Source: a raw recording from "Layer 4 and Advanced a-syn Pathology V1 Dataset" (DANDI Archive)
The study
Alpha-synuclein preformed fibrils, which seed Lewy-like aggregates, were injected into mouse primary visual cortex (V1), and neuronal calcium was imaged there in vivo: layer 4 at 3-6 months after injection, and another mouse line at 11-13 months.

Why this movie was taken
It is one of many runs collected to follow V1 activity, here a spontaneous run 3 months after injection in a live Scnn1a-Cre:GCaMP8s mouse. The file does not say whether this mouse got fibrils or was a control. GCaMP8s, mainly in layer 4 excitatory neurons, brightens when they fire; it does not label aggregates. Left: two-photon fluorescence at fixed contrast. Right: same field, dF/F against each pixel's 30th percentile in the clip, black 0% to white +122%; fine speckle is noise and embossed edges are tissue motion. Raw imaging was 10 Hz; four raw frames are averaged per movie frame (0.4 s), so brief events are blurred in time. The clip is a 59.6 s excerpt (raw frames 213-812 of 3000), rigidly aligned, smoothed and shrunk; bleaching is not corrected. Scale is not recorded, and the picture may be rotated or mirrored. No stimulus is listed.

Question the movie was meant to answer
Which cells, if any, change in calcium signal during spontaneous activity, when, and are any changes isolated or shared across the field?

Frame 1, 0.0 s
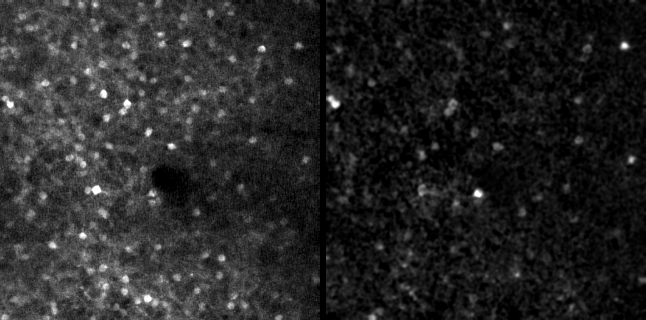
This is a sheet of layer 4 in the visual cortex of a live mouse, where the GCaMP8s-labelled neurons are mostly excitatory cells. In other work, these neurons receive thalamic input and excite one another and the layers above, while inhibitory cells, largely unlabelled here, keep firing sparse. Spikes open voltage-gated calcium channels, and calcium binding brightens GCaMP8s; pumps and buffers then clear the calcium, so each burst should appear as a quick rise and slower decay. With no stimulus listed, the run probes activity driven by ongoing network and brain state. Aggregates are not visible, and this mouse's treatment is unknown.

Dozens of small somata sit in a hazy neuropil of dendrites and axons, and the dark oval gap is probably a blood vessel. At this moment strong activity is sparse: a neuron beside that gap, a touching pair at the tissue's edge and a couple of distant cells stand well above their own baselines, while most somata stay near theirs. Several others are faintly raised. The brightest soma in raw fluorescence shows only a weak crescent of change, with a faint streak beside it, so its brightness probably reflects high indicator level or steady calcium; slight tissue motion could make the crescent. The haze is also slightly raised, by about 4-7% over the clip's typical level in every part of the field, so a weak shared component may accompany these isolated cells, but its cause cannot be told from one frame.

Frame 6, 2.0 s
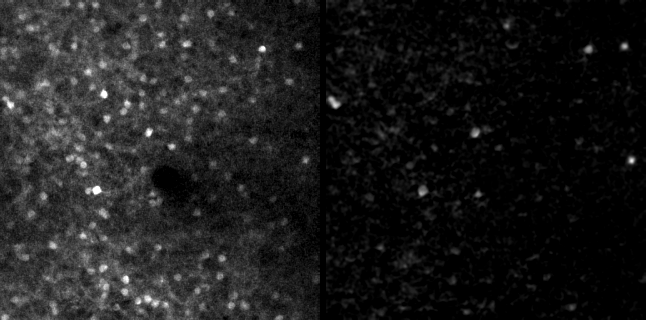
Individual layer 4 neurons are taking turns firing rather than surging together. The cell beside the vessel gap fades over about 2 s. GCaMP8s usually recovers faster than that after a single spike, so probably a burst tapered off while pumps cleared the calcium. A neuron across the field, faint at first, rises by 0.4 s, stays high until 1.2 s and then dims as its distant neighbour also declines. The cell farther down that side falls, then brightens again by 1.6-2.0 s, suggesting renewed firing. A soma above the gap switches on at 1.6 s, while a small one near the brightest soma peaks at 1.2 s and is nearly gone by 1.6 s. The touching pair declines but stays raised.

The brightest soma's crescent has filled into a modest whole-cell rise, so real calcium entry now seems likelier than motion alone. Background signal drifts down without a shared surge, so these staggered transients probably reflect sparse local drive held in check by inhibition, which is not imaged here.

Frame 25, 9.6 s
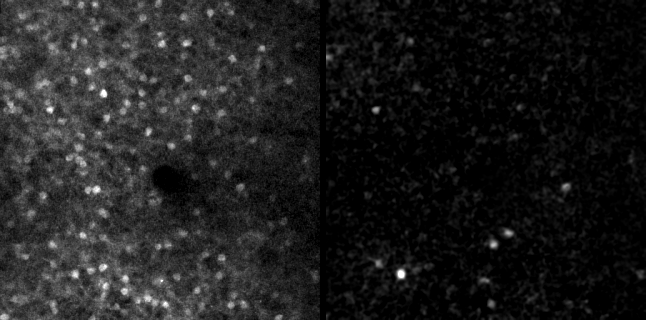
Activity passes from one small set of layer 4 neurons to another, across a deep, brief fall in fluorescence over the whole field. The cells active at 2.0 s fade, and by 4.0 s a loose cluster in one corner is active, dwindling over the next few seconds. Then two neurons far above the vessel gap peak at 8.0 s, one of them after an earlier peak near 6.8 s. By 8.4 s a strongly active soma and two close neighbours below the gap have switched on, and they stay raised at 9.6 s, longer than one spike's transient usually lasts, suggesting repeated firing. The cell above the gap brightens again weakly near 7.2 s, so it has more than one event. Nearby cells rising together probably share input or excite one another, though chance overlap is possible.

Between 4.0 and 5.6 s the haze drops to about 23% below its typical level, equally in all parts of the field, and typical somata fall nearly as much; both recover by 8.4 s. The corner cluster stays bright through it. The same cells remain in view with the same fine pattern, giving no sign of a change of plane. Withdrawal of shared neuropil input could contribute, but lost light or detection would also dim everything. Blood-volume change seems a weak sole cause, since GFP signals in mouse V1 shift by only about 1% on average at running onset (PMC12119086).

The brightest soma from the start also loses its modest rise, so part of its earlier brightness was a calcium transient.

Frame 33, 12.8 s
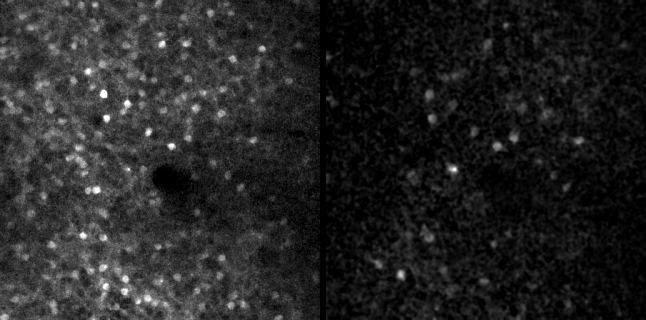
Activity moves from the cells below the vessel gap to a scattered group above and beside it, recruited one by one over almost 3 s. The two neighbours below the gap fade by about 11.2 s, while the strongly active soma declines slowly and is still raised at 12.8 s, so its firing is probably tapering rather than stopping abruptly. A cell across the gap rises from 9.6 s, peaks at 10.4 s and is nearly gone by 12.4 s. One neuron above the gap rises at 10.0 s and stays active. Farther above, one of two adjacent somata builds gradually from 10.0 s and the other follows by 11.2 s, overlapping without matching. The cell nearest the gap's upper side peaks around 12.4 s. A small cell to the side of the gap rises at 10.0 s, falls, then strengthens to 12.8 s, so it probably fired twice.

Synapses act within milliseconds, so these lags fit slowly rising shared drive better than a simple relay. Background also rises weakly and broadly by 12.0-12.8 s, perhaps from neuropil input, though focus or blood-volume shifts remain possible. Most somata still stay near baseline.

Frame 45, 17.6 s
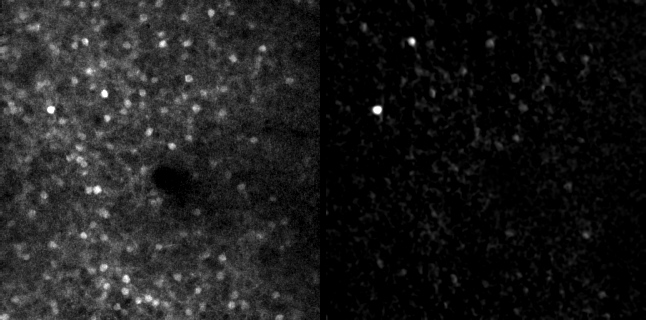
Layer 4 shifts from a loose, weakly shared episode to strong firing in just two isolated neurons. The small cell beside the gap peaks around 13.6 s, when another cell farther from the gap also brightens, but both then fade. The cell above the gap's far side peaks at 14.4-15.2 s, as does one of the adjacent pair farther above, and both decline by 17.6 s. These long decays probably reflect repeated spiking that tapers as calcium is cleared.

Most of the field then goes quiet, yet one of the two neurons far above the gap that fired at 8.0 s starts again. It begins to rise at 15.2-15.6 s, is about half-maximal at 16.0 s, reaches the display maximum (at least +122%) by 16.8 s and stays there at 17.6 s. A climb over more than 1 s, then a plateau, suggests sustained spiking. The other, some distance away, is raised by 17.2 s and strongest at 17.6 s. Their neighbours stay quiet, so cell-specific input is a likelier explanation than field-wide drive.

Background falls along with the earlier group, consistent with waning shared input, though a focus or blood-volume change could contribute.

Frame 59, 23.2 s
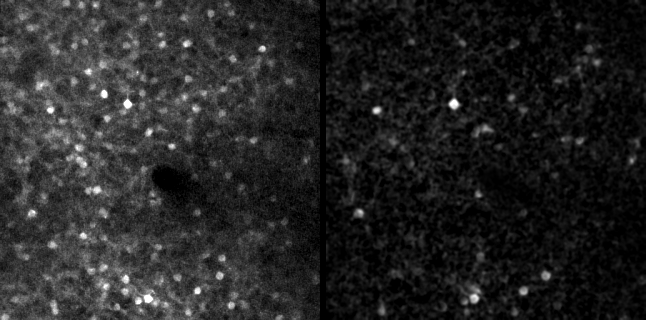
Layer 4 moves from one long, isolated burst to several small groups firing in turn, with a brief field-wide dimming on the way. The strongly active neuron stays far above baseline, dips slightly near 19.6 s, is back at the display maximum until about 22.0 s and has only begun to weaken by 23.2 s. More than 6 s of elevated calcium outlasts clearance after a single burst, so it probably kept spiking. Its companion falls by more than half by 18.4 s, then holds a moderate, fluctuating signal to 22.0 s, so the two are not locked together.

Around 18.0-18.4 s the haze drops almost 20% below its typical level everywhere, and typical somata drop with it. The burst persists through it. Loss of shared input or of collected light would both fit; the near-silence there is partly this dimming.

By 20.4 s neighbouring cells at the far side of the field rise with a local haze, perhaps dendrites and axons sharing input, as the cell just above the gap brightens again; all weaken by 23.2 s. Another group, far below the gap, starts at 22.4 s and strengthens.

A neuron near baseline at 22.4 s jumps by 22.8 s and is intense at 23.2 s, consistent with a sudden burst. The tissue barely moves then, so motion is an unlikely cause, although background rises broadly too.

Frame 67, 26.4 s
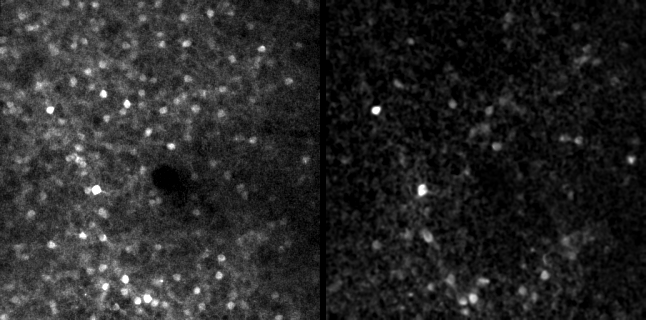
Layer 4 lets one strong burst wind down in two steps while its long-active neuron surges again and a new burst starts beside the vessel gap. The neuron that jumped at 23.2 s dims by 24.0 s, returns to the display maximum at 24.4 s, then declines to about a third of it by 26.4 s. The rebound within one cell body suggests a second burst before calcium is cleared. The strongly active neuron seen since 16 s never returned to baseline: it sagged to about +85% at 24.4 s, strengthens from 25.2 s and is again at maximum, so it probably resumed rapid spiking.

Background is lowest near 25.2 s, when the group far below the gap has also weakened. The soma beside the gap that was brightest in raw fluorescence at the start, only faintly raised at 25.2 s, is strong by 26.0 s and at maximum by 26.4 s. A thin process leaving it brightens too, probably a dendrite filling with calcium as spikes spread back into it. A soma below it rises as well, the lower group recovers, and a haze follows. This looks like strong single-cell firing on weak shared drive, although a focus shift could add to the haze.

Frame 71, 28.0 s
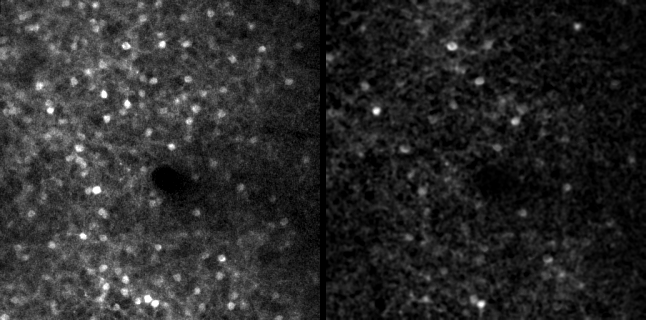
Layer 4 lets the strong burst beside the vessel gap run down while one distant neuron keeps firing and a new set above the gap is recruited. The soma beside the gap dims smoothly from 26.4 s to about half its peak by 28.0 s, and its process fades too, as expected when spiking slows and calcium is cleared. It stays bright in raw fluorescence, so it probably also has high indicator content or resting calcium. The distant neuron barely weakens, so it is probably still spiking.

In the group far below the gap, one cell fades as its close neighbour jumps to the display maximum at 27.2 s and stays strong: even adjacent cells keep separate timing.

Above the gap, several somata rise from 27.2-27.6 s, and another is clear only at 28.0 s. The strongest becomes a ring, probably because GCaMP8s is largely excluded from the nucleus. Weak, broad background rises with them from 27.6 s, consistent with shared input, though a focus shift could add to it.

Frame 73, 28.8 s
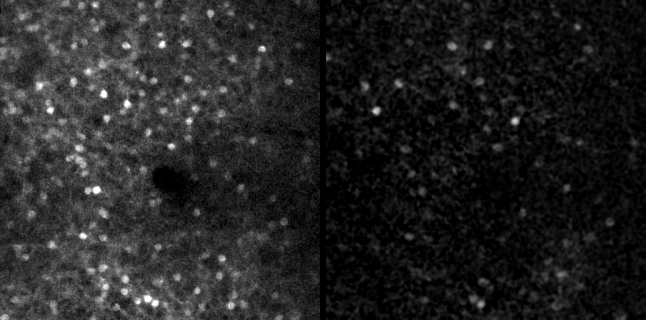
Layer 4 loses the weak shared rise within about 0.8 s, while a handful of neurons stay active on their own schedules. The background falls steadily to 28.8 s, but the soma just above the vessel gap strengthens by 28.4 s and stays high, and the long-active distant neuron dims only slightly. Their signals therefore do not simply follow the background, and both cells are probably still spiking or only beginning to clear calcium.

The ring-shaped soma and another cell recruited above the gap dim, as does the brighter cell of the pair far below it. Meanwhile a neuron between the ring cell and the distant neuron appears faintly at 28.4 s and is clear at 28.8 s, and the ring cell's neighbour also strengthens, so recruitment continues as the shared signal wanes.

A local haze far below the gap outlasts the general decline, perhaps because dendrites and axons there still receive input. Falling shared drive would explain the background loss, but a focus or blood-volume change could too.

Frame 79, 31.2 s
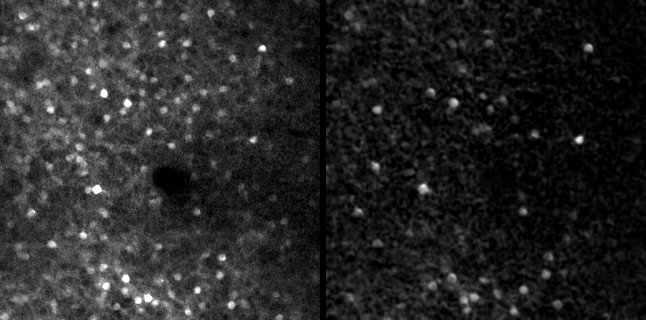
Layer 4 hands activity from the cells that outlasted the last shared rise to a widely spread set, partly of cells that fired before, building over about 2 s. The soma just above the vessel gap falls to less than half by 30.0 s, so its firing has probably stopped and calcium is clearing. The long-active distant neuron sinks to its lowest level in 15 s at 30.8 s, still about +43%, then partly recovers at 31.2 s, consistent with renewed spiking.

The cells differ in tempo. The soma beside the gap that burst at 26.4 s climbs unevenly to a moderate signal at 31.2 s, probably as calcium from repeated spikes adds up. A neuron on the opposite side turns on at 29.2 s, dips at 30.4 s and rebounds by 30.8 s, suggesting two bursts. Two cells above the gap peak at 30.8 s and are already dimming; one is the neuron that burst at 23-24 s, so cells are re-used.

Far below the gap, signals are weak at 30.4 s, yet several somata are raised by 31.2 s with a weak haze. Shared local input could recruit them, though slight motion or a focus shift may exaggerate this near-simultaneous rise.

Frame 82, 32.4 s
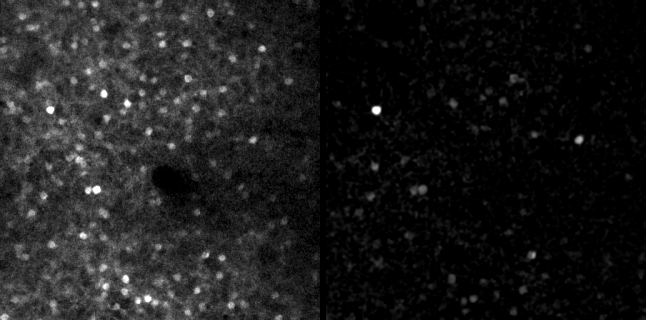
Layer 4 drops out of its weak shared rise while its long-active neuron surges for a third time and stands almost alone. This is the cell far above the gap that has stayed raised since about 15.6 s. It was moderate at 31.2 s, is close to the display maximum by 31.6 s and at it by 32.4 s, so it is probably spiking hard again. The neuron on the gap's opposite side stays strong too.

Elsewhere activity drains away: the soma beside the gap dims, the group far below the gap fades, and the background, still hazy at 31.6 s, falls to a low by 32.4 s. Waning shared input fits, but so does a focus or blood-volume change. The persistent burst does not follow that fall.

Recruitment continues even so. The dimming soma's touching neighbour, barely visible at 32.0 s, is clear at 32.4 s, so even adjacent cells are out of phase. A neuron below the gap and another above it also appear at 32.4 s, pointing to cell-specific drive rather than field-wide drive.

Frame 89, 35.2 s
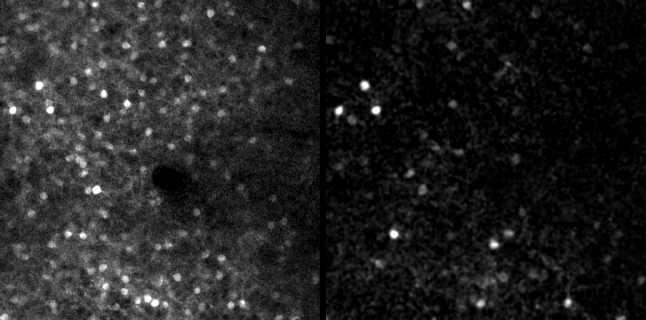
Layer 4 stays nearly silent for about a second around one bursting neuron, then recruits a new set as weak shared drive probably returns. The long-active neuron far above the gap stays at the display maximum throughout its third surge, now more than 3 s, which suggests sustained spiking. The neuron on the gap's opposite side fades by 33.6 s, as calcium clearance after firing would predict. The soma beside the gap and its touching neighbour also dim; the soma recovers by 34.4 s.

Two neurons near the sustained burst then join it almost together: both are faint at 34.0 s, rising at 34.4 s, strong by 34.8 s and intense at 35.2 s. Shared input or mutual excitation could link this pair. They start nearly 3 s after the third surge did, which argues against a direct synaptic relay from that cell.

Below the gap, one soma switches on even more sharply, between 34.0 and 34.4 s, with a local haze, and several more brighten at 35.2 s. Background spreads by 34.8 s, consistent with neuropil input, though a focus shift could contribute.

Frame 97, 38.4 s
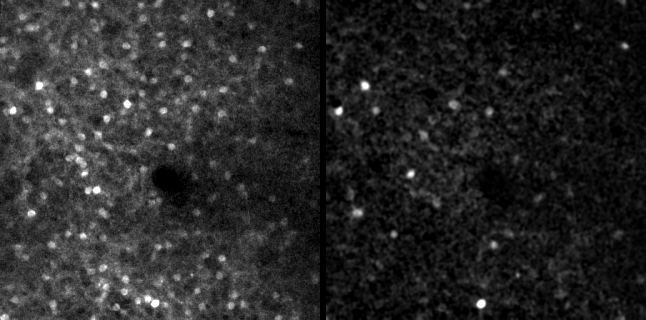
Layer 4 lets its long-active neuron finally subside while the two cells that joined it stay matched and a new set is recruited. The three far above the gap are intense together until about 37.2 s, then the long-active cell falls to about half the display maximum by 38.4 s, probably as its spiking slows and calcium is cleared. The other two remain high. Having started within 0.4 s of each other, they may share input or be coupled, while the first cell follows its own course. Below the gap, one soma fades gradually from 35.2 s and another holds until 37.2 s before dimming, while a third, much farther down, climbs to the display maximum by 35.6-36.0 s and stays there, probably still spiking.

Beside the gap, a moderately active neuron becomes intense at 37.2 s, while its close neighbour peaks at 36.8 s and fades. A distant cell across the field strengthens from 36.8-37.2 s, and several more appear by 38.4 s.

Background rises at 36.8 s, wanes, and returns at 38.4 s. Neuropil input would fit. The dark vessel gap cannot test for a uniform change in light, because it lies below the display floor, and a focus shift remains possible.

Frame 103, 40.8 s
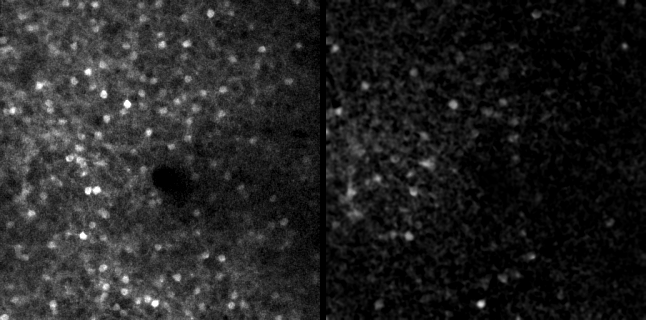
Layer 4 winds down its strongest bursts while activity becomes concentrated on one side of the vessel gap. The last two of the trio far above the gap dim together to about half the display maximum by 40.8 s, as spiking probably slows and calcium is cleared; the long-active neuron, raised for some 24 s, drops to a faint signal. The intense neuron beside the gap also declines. The one much farther down holds near maximum to about 40.0 s and is still strong.

On the active side, a soma peaks at 38.8-39.2 s with a thin process, probably a dendrite filling with calcium. As it fades, a neighbour along that process peaks at 40.0 s. Another soma shows branching processes at 39.2 s and stays raised, and two more cells strengthen by 40.8 s, one beside a fading neighbour.

Background peaks at 39.2 s, about 10% above its typical level, then falls, becoming low on the gap's other side while haze persists around these cells. Local neuropil input could explain this, but a tilt or uneven focus shift could also darken one side.

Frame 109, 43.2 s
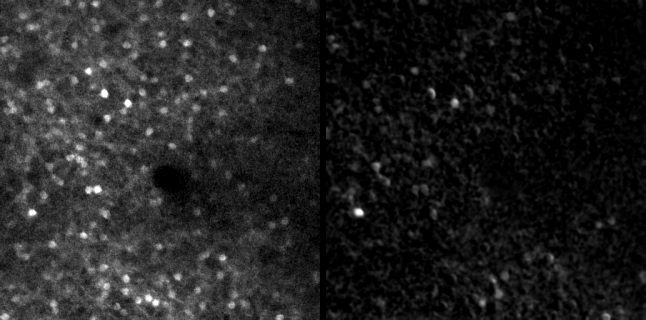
Layer 4 fires a second, stronger burst in one soma on the active side of the vessel gap, just as the last carry-over from earlier, the neuron far below the gap, stays high until about 42.0 s and then drops. The bursting soma is the one that peaked at 38.8-39.2 s. It had sunk to about a third of the display maximum by 41.2 s, brightens by 42.0 s, and is at or near the maximum from 42.4 s to 43.2 s, so it probably resumed intense spiking. The thin process toward its neighbour brightens through 42.4 s and then fades although the soma stays bright, so part of that signal probably belongs to the neighbour or to another cell.

Above the gap, the already raised soma climbs to a peak at 42.0-42.4 s, and another peaks at 42.4 s; both then decline. In the touching pair beside the gap, one cell is active first and the other joins by 41.6 s; both then fade together, so neighbours sometimes overlap as well as alternate.

Background spreads weakly by 42.4 s and falls from 42.8 s, consistent with brief shared input. Matching crescents on several cells then point to slight tissue motion, so those rims alone do not show firing.

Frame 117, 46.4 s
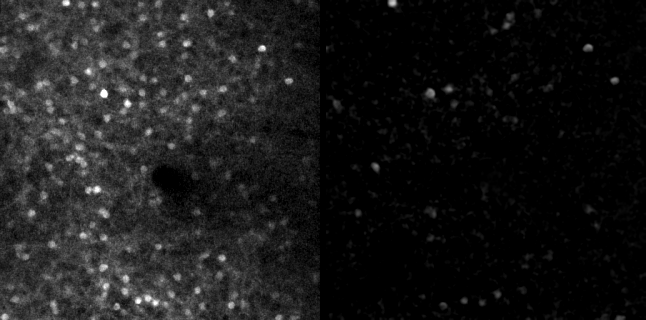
Layer 4 ends one strong burst as another begins in a soma at the edge of the field, far above the vessel gap. The bursting soma on the active side holds near maximum until 43.6 s, then dims smoothly to near baseline by 46.4 s, probably as spiking stops and calcium is cleared. The edge soma jumps between 43.6 and 44.0 s, sits at the display maximum by 44.8-45.2 s and is still strong at 46.4 s, so it is probably spiking repeatedly. A neuron higher on the active side peaks at 45.2 s.

Above the gap, one soma's crescent fills into a whole-cell rise by 44.8-45.2 s and persists, so calcium entry there is likelier than motion alone. Its previously active neighbour weakens as a third cell close by appears, so local timing again differs.

Far above the gap on the other side, two neurons rise faintly together at 44.8 s, but one peaks at 45.2 s and the other later, suggesting separate spiking after a similar start. The group far below surges briefly with haze at 45.2 s. Background then falls to a low while several somata stay raised, consistent with lost shared input, though a focus shift could contribute.

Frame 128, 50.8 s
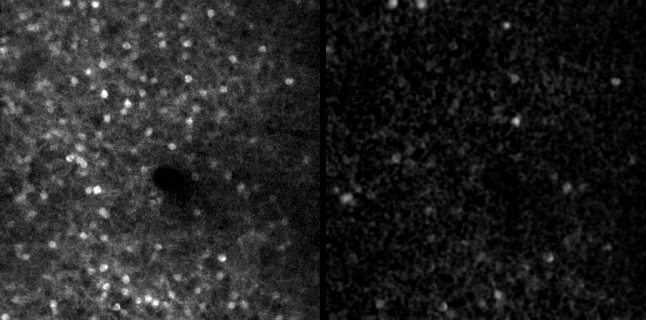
Layer 4 settles into sparse firing, with a few moderate bursts that overlap without matching. The soma at the field's edge stays raised throughout after its burst, probably because it keeps spiking at a lower rate. The soma above the gap whose rise persisted at 46.4 s falls back by 48.0 s while its close neighbours outlast it slightly. Of the two neurons far above the gap that rose together at 44.8 s, one fades by 48.0 s. The other dips at 46.8 s, returns at 47.2-48.0 s and declines slowly to 50.8 s, supporting separate spiking after a similar start.

A soma above the gap switches on by 47.6-48.0 s, stays strong through 49.2 s and fades to half by 50.8 s, as its firing probably tapers and calcium is cleared. Just below it, a second soma builds from a modest level at 49.6-50.0 s to a strong signal at 50.8 s. The lag of about 2 s makes direct relay unlikely. The neuron far below that burst at 36-40 s flares again at 47.6-48.0 s and decays over about 2 s, suggesting a short burst.

Weak background returns by 47.6-48.0 s, first above the gap, without recruiting most somata; faint neuropil input or slight focus drift could explain it.

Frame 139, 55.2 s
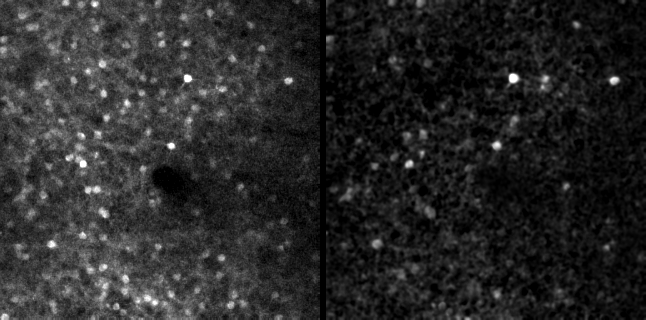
Layer 4 passes through a quiet spell, then rebuilds into scattered firing over about 2.5 s. The soma above the vessel gap that was strong at 50.8 s falls by half at 51.6 s, flares again at 54.4 s and weakens by 55.2 s, so it probably fires in short bursts. At the 52.8 s lull background is low but several cells stay raised, including the soma at the field's edge, a far-side neuron and one in the cluster to one side. A neuron across the gap rises at 52.8 s, peaks at 53.2 s and declines gradually through 55.2 s, as expected when firing slows and calcium is cleared.

Recruitment is then graded. The neuron just above the gap is faint at 53.6 s and intense by 54.8-55.2 s. The soma farther above that fired at 48-49 s climbs from 53.6 s and reaches the display maximum by 55.2 s, probably as calcium from repeated spikes adds up. In the side cluster, one cell is strongest at 52.4 s and dims as a near neighbour brightens at 55.2 s, again showing separate local timing.

Background returns weakly at 53.6 s, dips, and spreads at 55.2 s. Shared neuropil input could bring cells nearer threshold, though focus drift remains possible.

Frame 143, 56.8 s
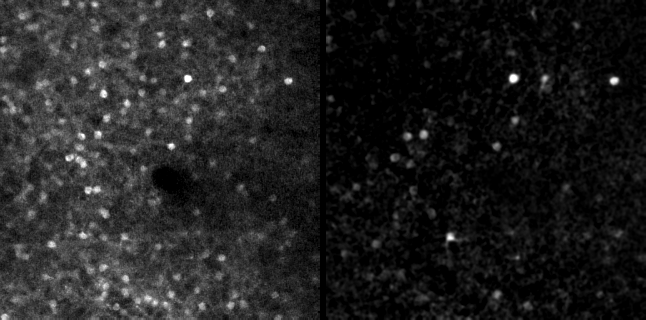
Layer 4 loses its weak shared signal while strongly driven neurons keep firing and a few new ones join. Background falls steadily to 56.8 s, most deeply above and to the cluster side of the gap, yet two widely separated neurons far above it stay intense throughout. They are probably still spiking, while the soma just above the gap dims gradually as its firing tapers and calcium is cleared.

In the side cluster, the cell brightest at 55.2 s fades as a neighbour peaks around 56.0 s and a close pair strengthens together by 56.4-56.8 s. Shared input could link that pair, while their neighbours follow different timing.

Below the gap, a small angular cell body with thin processes emerges faintly at 56.0 s and is bright by 56.4 s. Calcium entering soma and dendrites during a burst would fit. However, it remains dim in raw fluorescence, so a slight focus shift bringing it into plane could exaggerate the rise and also contribute to the background loss.

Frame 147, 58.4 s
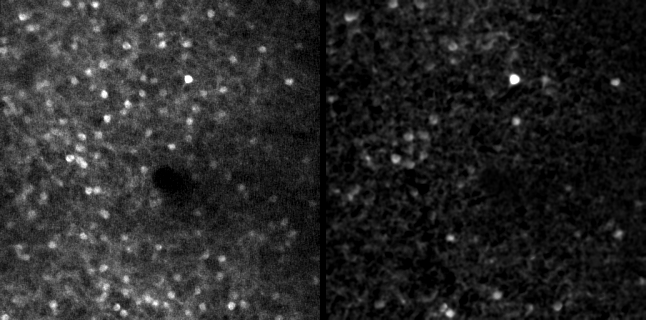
Layer 4 regains a weak shared rise while its two strongest bursts part ways. One of the neurons far above the vessel gap stays near the display maximum, probably still spiking. Its distant counterpart dims steadily to a modest signal by 58.4 s, as expected when firing tapers and calcium is cleared. The soma just above the gap fades almost to baseline.

In the side cluster, the close pair weakens unevenly as a neighbour peaks at 58.0 s. Another cell nearby rises by 57.6-58.0 s and then dims, so local timing remains cell-specific. Separate neurons strengthen at the field's edges and in the far-lower group.

The angular cell below the gap loses its process signal and dims before the background recovers at 58.0-58.4 s. That order favours a real burst being cleared, without excluding a focus shift. Returning neuropil input could explain the broad rise, but slight displacement and edge crescents at 58.4 s suggest tissue motion inflates it.

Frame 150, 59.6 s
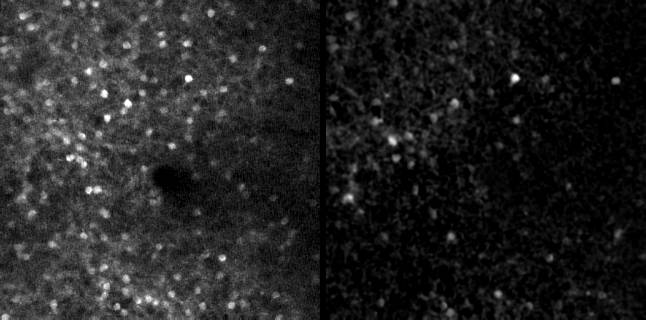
Layer 4 hands activity to new neurons in the side cluster while its long burst far above the vessel gap finally begins to ease. That neuron stays near the display maximum until 59.2 s and is slightly weaker at 59.6 s, so its firing may be starting to taper.

In the cluster, the leading cell dims as a close neighbour, faint at 58.8 s, becomes strong by 59.2 s and holds. A soma between the cluster and the bursting neuron and another at the field's edge strengthen by 59.6 s, while the far-lower group fades.

The broad rise vanishes by 58.8 s, supporting motion inflation at 58.4 s. Haze then returns mainly on the cluster side, consistent with local neuropil input, though a tilt or focus shift remains possible.

Across the clip, strong events are mostly cell-specific and staggered, over weak, intermittent shared signal. With treatment unknown and aggregates unlabelled, this pattern cannot be tied to alpha-synuclein pathology.

